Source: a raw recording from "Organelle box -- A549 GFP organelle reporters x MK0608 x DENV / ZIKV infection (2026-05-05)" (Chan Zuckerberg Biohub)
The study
Live A549 human lung adenocarcinoma cells carry one GFP organelle marker and one mCherry virus reporter. Wells combine no infection, dengue or Zika virus with MK-0608 (an inhibitor of viral genome replication) or its solvent DMSO.

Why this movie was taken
It is one of 15 fields from well E4 (Zika virus plus DMSO), part of a collection comparing organelles across infection and drug conditions; uninfected wells with DMSO (E2) or 30 µM MK-0608 (E3) share this marker. Nobody chose it for what it shows. Top left: GFP-SEC61B (endoplasmic reticulum), maximum projection that may not span the whole cell depth. Top right: label-free phase, one plane. Bottom left: mCherry pAL17, a Zika translocation sensor; from general knowledge, not the record, such sensors are anchored in the endoplasmic reticulum and enter the nucleus once cut by the viral protease. Bottom right: merge, GFP green, mCherry magenta. Four frames at 0, 6, 12 and 18 h after the first; filming began a few hours after virus was added, dose not given. 0.353 µm per pixel. Gamma 0.7, fixed contrast; the brightest parts can saturate. No bleaching, drift or focus correction. Cells can move, divide or detach unseen between frames.

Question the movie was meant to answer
Do the endoplasmic reticulum marker, the sensor's location and cell appearance change over 18 h in this Zika-exposed well, and if so when and in which cells?

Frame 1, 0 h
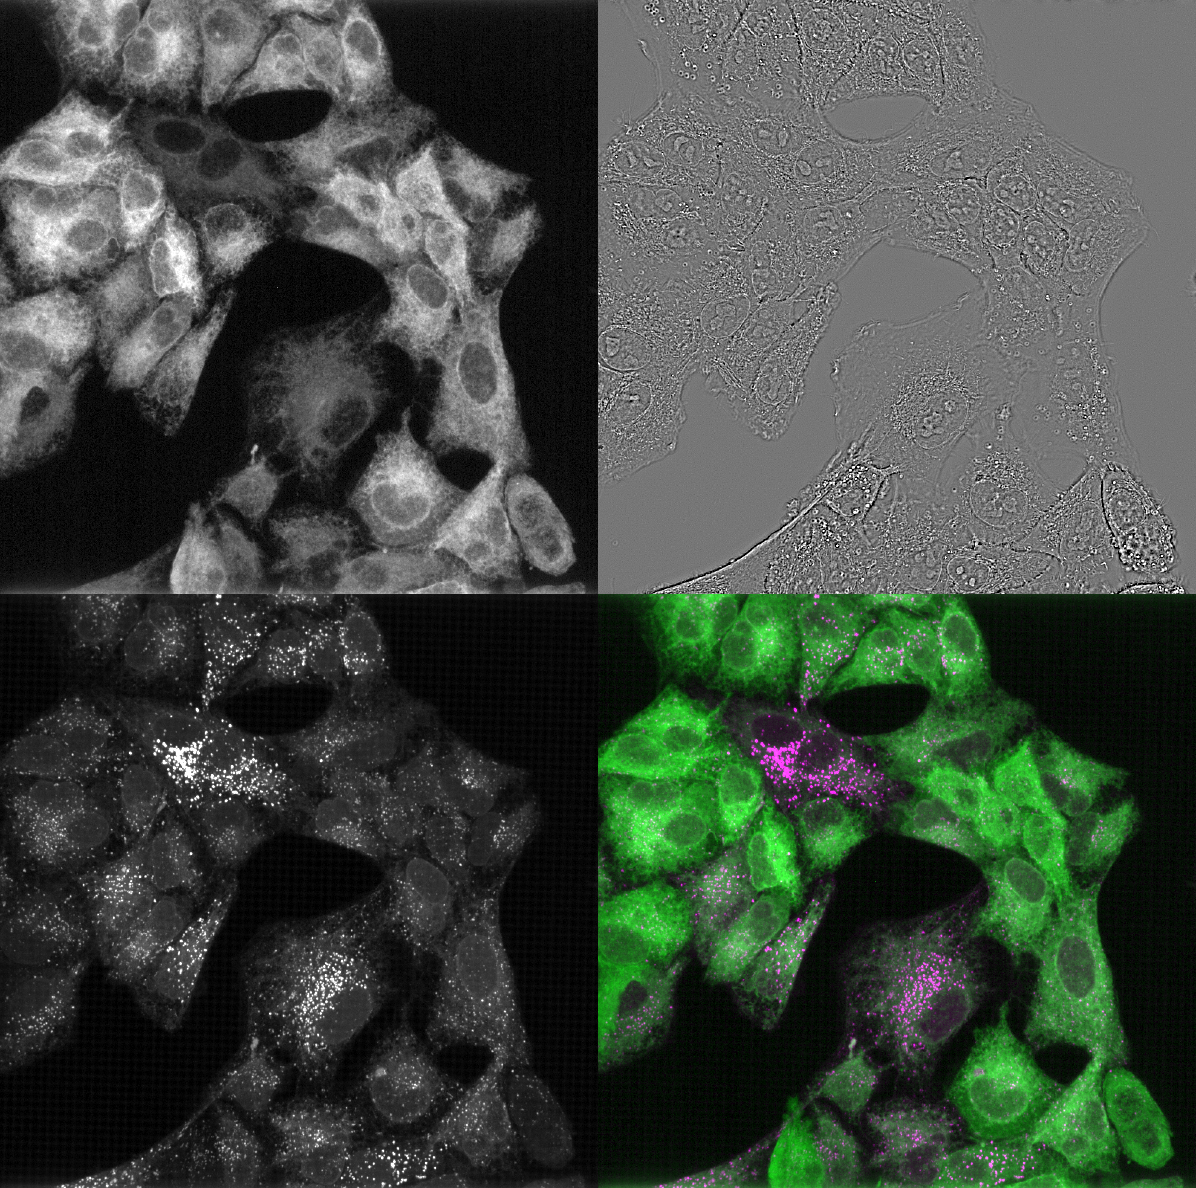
These A549 cells form an epithelial-like sheet in which the endoplasmic reticulum (ER), marked by SEC61B, a subunit of the protein-translocation channel, runs from the nuclear envelope to the cell edge. Zika is known to translate its polyprotein on this membrane, cut it with the NS2B-NS3 protease and remodel the ER into replication compartments. Because DMSO leaves replication unblocked, the experiment asks which cells build up enough protease to free the sensor into the nucleus, and whether their ER changes with it.

At this point no cell shows clear sensor activation: nuclei are dim in mCherry, no brighter than the surrounding cytoplasm in most cells. A few hours after virus addition, that fits either uninfected cells or infection too early to produce enough protease. The sensor sits in a faint cytoplasmic haze plus bright puncta, probably lysosomes or aggregates holding acid-resistant mCherry, and not evidence of cleavage. Puncta are densest in a SEC61B-poor region containing two nuclei and in a broad, spread cell beside the gap, so expression already varies between cells. The ER looks reticular and perinuclear, without obvious collapse, and most cells are flat with distinct nucleoli. One compact, oval, phase-dense cell at the sheet's lower edge is an exception, perhaps dividing, stressed or loosely attached.

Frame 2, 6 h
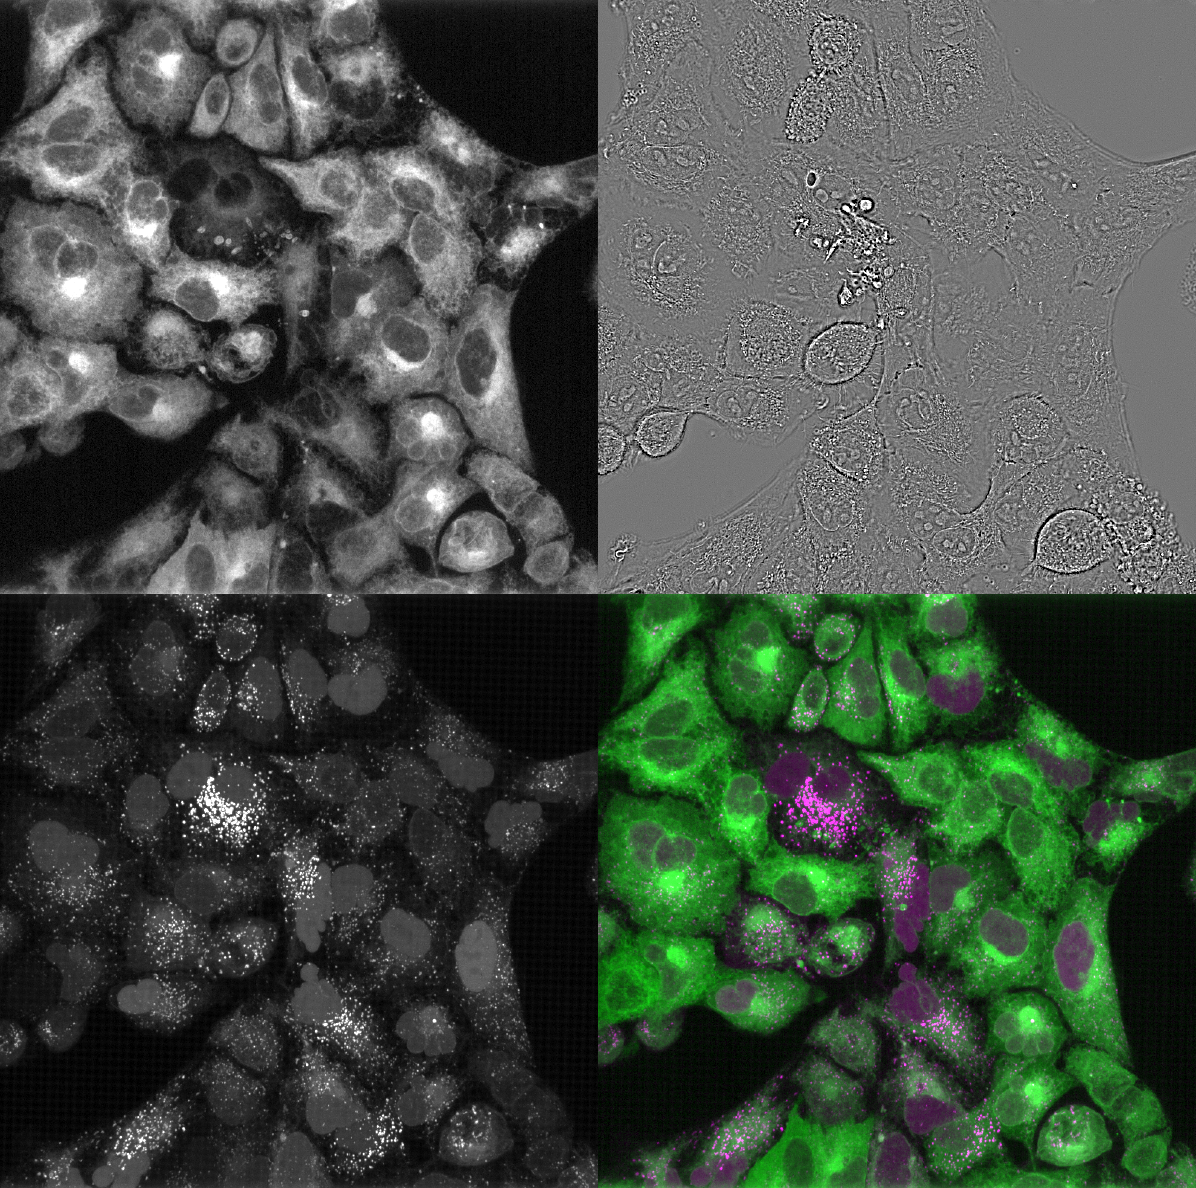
Many cells now appear to be making enough active Zika protease to cut the sensor: mCherry fills their nuclei above the surrounding cytoplasm, including both nuclei of the SEC61B-poor region, while its puncta persist. About half of the nuclei sampled exceed twice their cytoplasm, against none at 0 h. Activation is uneven, and several neighbours still have dim nuclei, consistent with different infection times or sensor levels.

The ER is reorganising too. In many cells SEC61B has gathered into a compact patch beside the nucleus, which dense patches in the uninfected wells do not match. In other work Zika concentrates ER into perinuclear compartments rich in viral proteins and double-stranded RNA [PMC10754076] and arranges microtubules as a cage around them [PMC13517270]. Adjoining nuclei are often indented, kidney-shaped or lobed, and the patch may press on them; lobed nuclei also occur in uninfected wells, so shape alone does not report infection.

The two responses are loosely coupled. The large binucleate cell on the left already shows both, with nuclei about as bright as those of the SEC61B-poor cell. The large cell at the right edge has a sensor-filled yet still oval nucleus and no compact patch, suggesting release can precede overt remodelling. Conversely, the cell just below the SEC61B-poor one has a strong patch but a nucleus hardly above its cytoplasm, perhaps from low sensor expression.

Cells have spread across the gaps, but several are rounded and phase-dense, and fragments lie over the centre; this could be stress, death or, for some, division.

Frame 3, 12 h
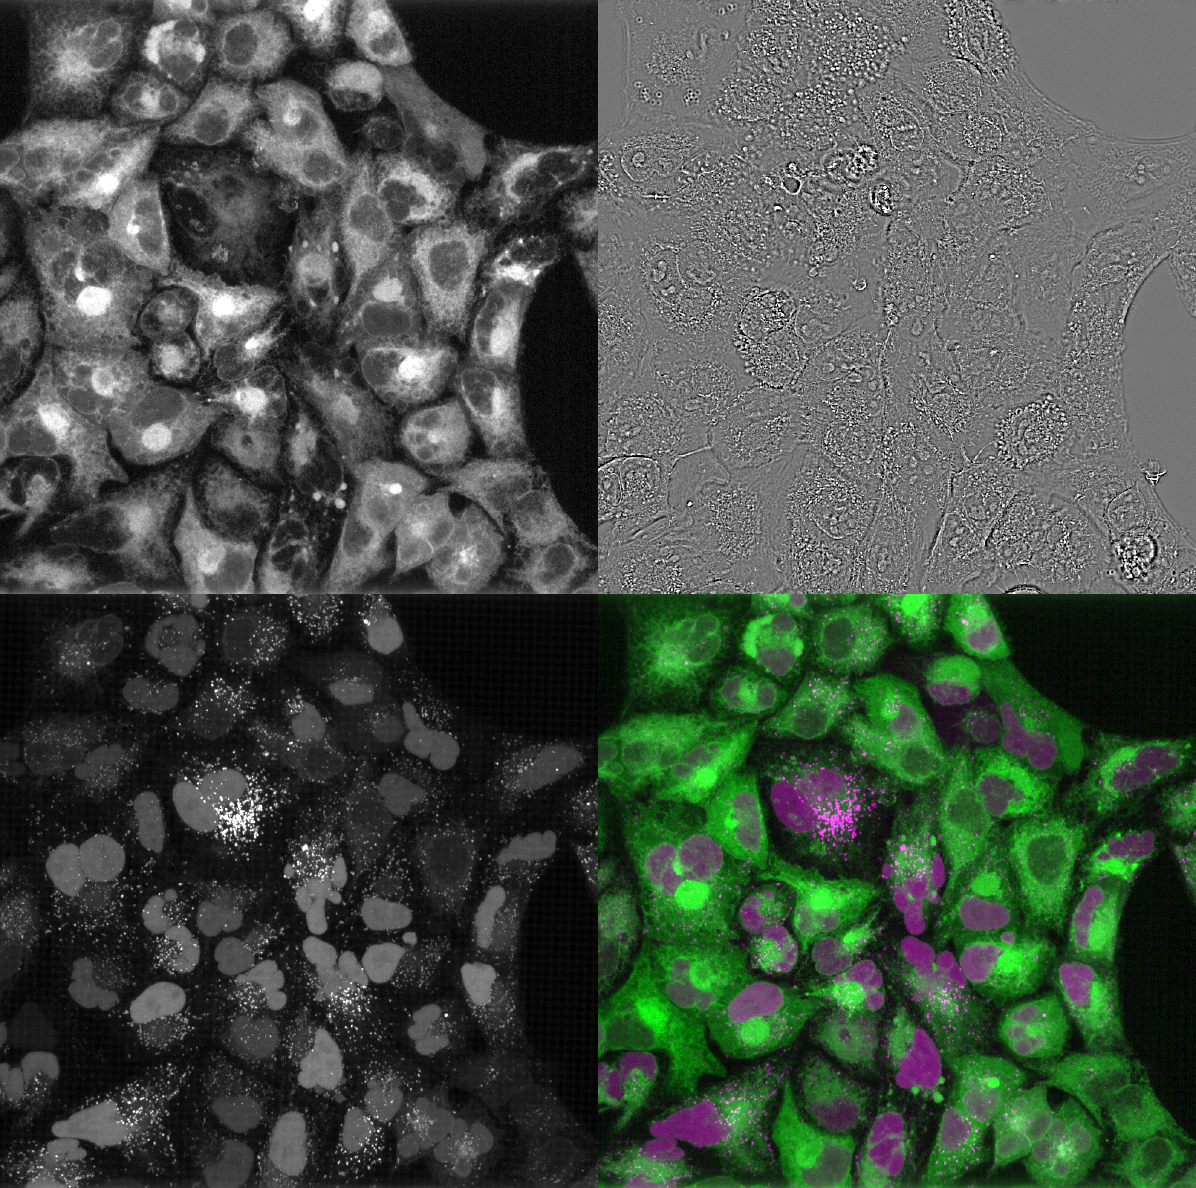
Protease activity has kept building and spreading through the sheet: cleaved sensor now fills most nuclei, generally more brightly than at 6 h, while the cytoplasmic haze thins, as expected if sensor is leaving the ER for the nucleus. Nuclear signal roughly doubles in both the SEC61B-poor binucleate cell and the large binucleate cell on the left. The cell just below the SEC61B-poor one, which had a patch but a dim nucleus at 6 h, now has a filled nucleus, so delayed sensor accumulation explains it better than the low expression I suggested.

ER remodelling has advanced as well. Many SEC61B patches are rounder, denser and pressed against nuclei, which curve around them or split into lobes. One central, SEC61B-poor cell already has a nucleus broken into several lobes beneath a round ER patch. This fits growing membrane compartments bending the nucleus, but uninfected wells also contain lobed nuclei by this time, so part of the lobing may be ordinary for these cells; because the cells remain spread, it probably isn't apoptotic fragmentation. The SEC61B-poor binucleate cell has brighter nuclei but only a diffuse central ER glow, so the two responses remain only partly coupled.

A few cells, such as one right of centre, keep an oval, dim nucleus and reticular ER, suggesting late or absent infection. The sheet has filled the lower-left gap, and few cells are rounded, so widespread detachment isn't evident.

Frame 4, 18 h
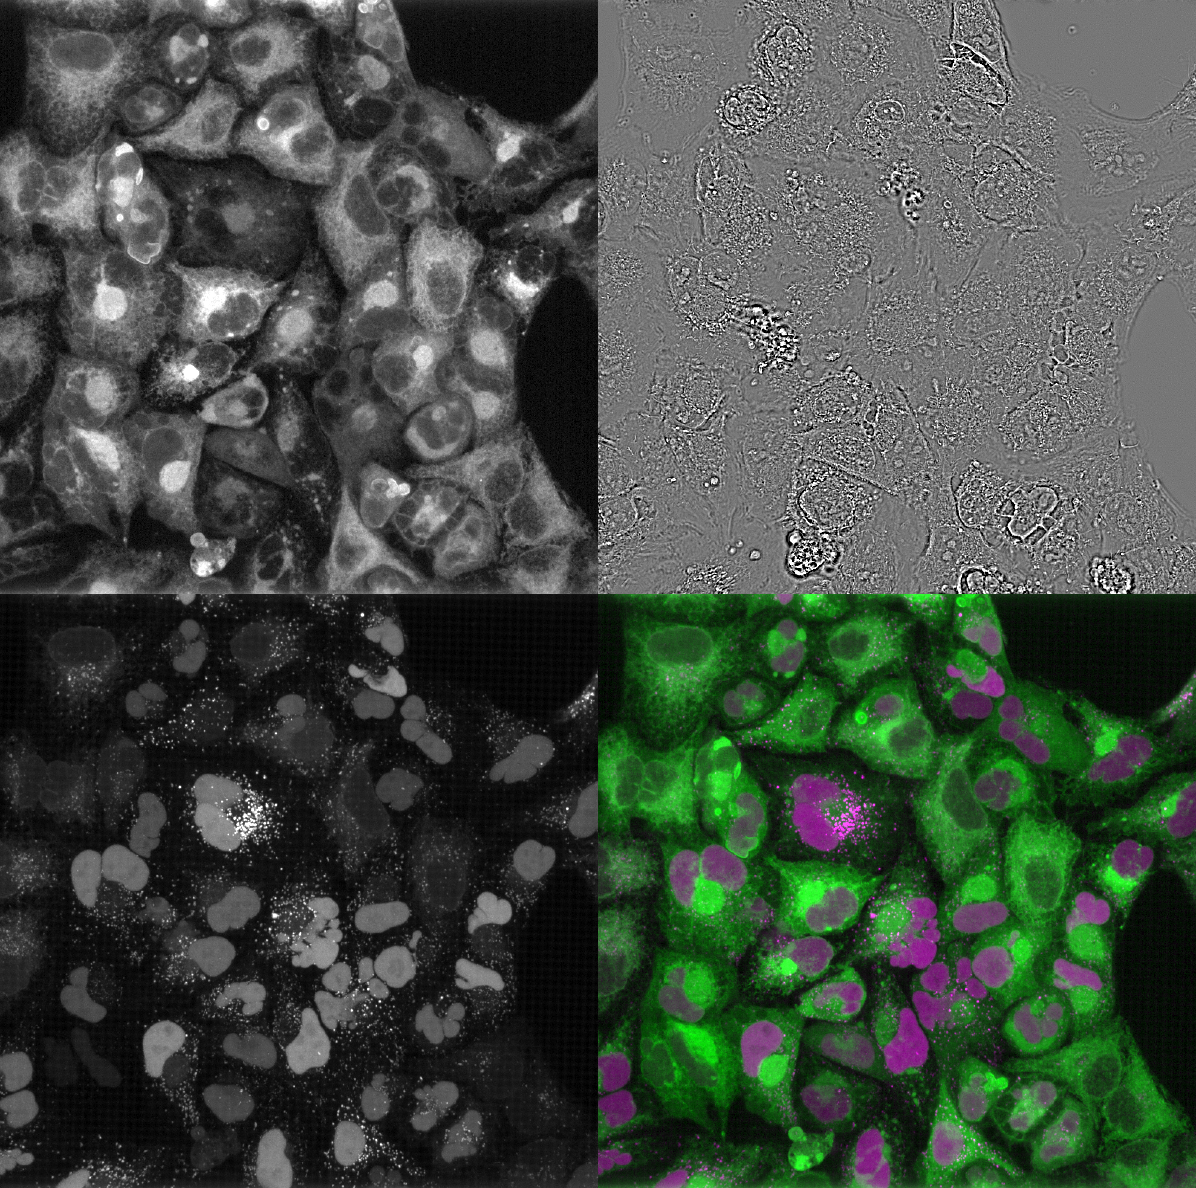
Infected cells are sustaining both responses rather than collapsing: cleaved sensor still fills most nuclei, brightening further in both binucleate cells, while the share of the sheet with strongly filled nuclei has levelled off. Many SEC61B patches persist beside nuclei at about 100 to 150 µm², with little further growth. The SEC61B-poor binucleate cell now condenses its faint central ER into a discrete round patch beside its sensor-filled nuclei. There, I read the 12 h mismatch as a lag, with protease activity detectable before ER compaction.

In several cells SEC61B also marks very bright plates, rings and clustered bodies. A cell next to the SEC61B-poor one has bright plates and an intensely outlined, folded contour at its nucleus. These could be stacked or whorled ER, which would mean remodelling now extends beyond one perinuclear patch, but the images cannot show membrane arrangement.

In the central cell lobed at 12 h, the nuclear lobes now cluster around one side of a round ER patch, perhaps from sustained crowding.

Damage is more apparent locally. The rounded pair left of centre is no longer recognisable and phase-dense debris lies there, suggesting death or detachment; a spread cell with a filled nucleus and a patch occupies that place, so one may instead have flattened. A SEC61B-bright, blebbed body near the lower edge is probably a dying cell or remnant. Most of the sheet stays attached, and several cells, including the one right of centre, keep dim oval nuclei and reticular ER, so they may be uninfected, resistant or poor sensor expressers.

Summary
Zika virus makes its proteins on the ER and remodels that membrane for replication, while its protease cuts the ER-anchored sensor so that mCherry can enter the nucleus. At 0 h, SEC61B showed mostly reticular ER, nuclei were dim in mCherry, and the bright sensor puncta, present in uninfected wells too, were probably lysosomes or aggregates. By 6 h, mCherry filled many nuclei, and SEC61B had gathered into compact patches beside nuclei that were often indented. By 12 h, nuclear mCherry was much brighter and more widespread, the cytoplasmic haze had thinned, and the patches were denser and rounder; one central nucleus was already a set of lobes. At 18 h, both changes persisted. The SEC61B-poor binucleate cell gained a discrete patch only then, long after its nuclei filled, and several cells showed very bright SEC61B plates and rings. The infected sheet thus underwent uneven but sustained remodelling, probably because cells differed in infection timing and sensor level. A few cells kept dim oval nuclei and reticular ER. Rounded cells and debris suggest local death, but most of the sheet stayed attached.

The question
Yes, the sensor and the ER marker clearly change; cell appearance changes less specifically. The sensor's move into nuclei and ER compaction are both absent or weak at 0 h, evident in many cells at 6 h and widespread at 12 and 18 h, so onset falls between 0 and 6 h for the earliest cells, and the largest rise in nuclear mCherry falls between 6 and 12 h. Uninfected fields with DMSO or MK-0608 show neither sensor-filled nuclei nor comparably dense patches over the same 18 h, which ties both to virus exposure. They do contain lobed nuclei and rounded cells, so those features are weaker evidence. The SEC61B-poor cell, the left binucleate cell and the unresponsive cell right of centre show the variation. Six-hour gaps make event order and many cell identities uncertain. Without infected cells given MK-0608, dependence on viral genome replication remains an inference.

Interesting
First, the two responses come in different orders. The SEC61B-poor cell fills its nuclei by 6 h but shows a discrete patch only at 18 h; the cell just below it has a patch at 6 h and fills its nucleus by 12 h; the left binucleate cell has both at 6 h. Sensor and marker expression may set detection time. Confidence is moderate; frequent imaging with NS3 and double-stranded RNA staining would test it.

Second, nuclei become lobed around patches in cells that stay spread, which argues against apoptosis. Whether the patches cause it is uncertain, because uninfected wells also have lobed nuclei, and some apparent lobes may be separate nuclei. In other work Zika compartments carry a microtubule cage [PMC13517270], yet their growth and movement did not need microtubules or actin [PMC10754076]. Counting lobed nuclei blind in both conditions, with lamin imaging and microtubule depolymerisation after patches form, would help.

Third, sensor puncta thin out across the sheet, to about half their area by 18 h, and in the SEC61B-poor cell while its nuclei brighten. A second Zika field loses about as much; uninfected fields range from a slight gain to a loss of about a third. Cleavage may divert newly made sensor from lysosomes, or puncta may be degraded or diluted. Nuclear brightening argues against bleaching alone, but confidence is low. Lysosomal staining and a cleavage-resistant sensor would distinguish these.

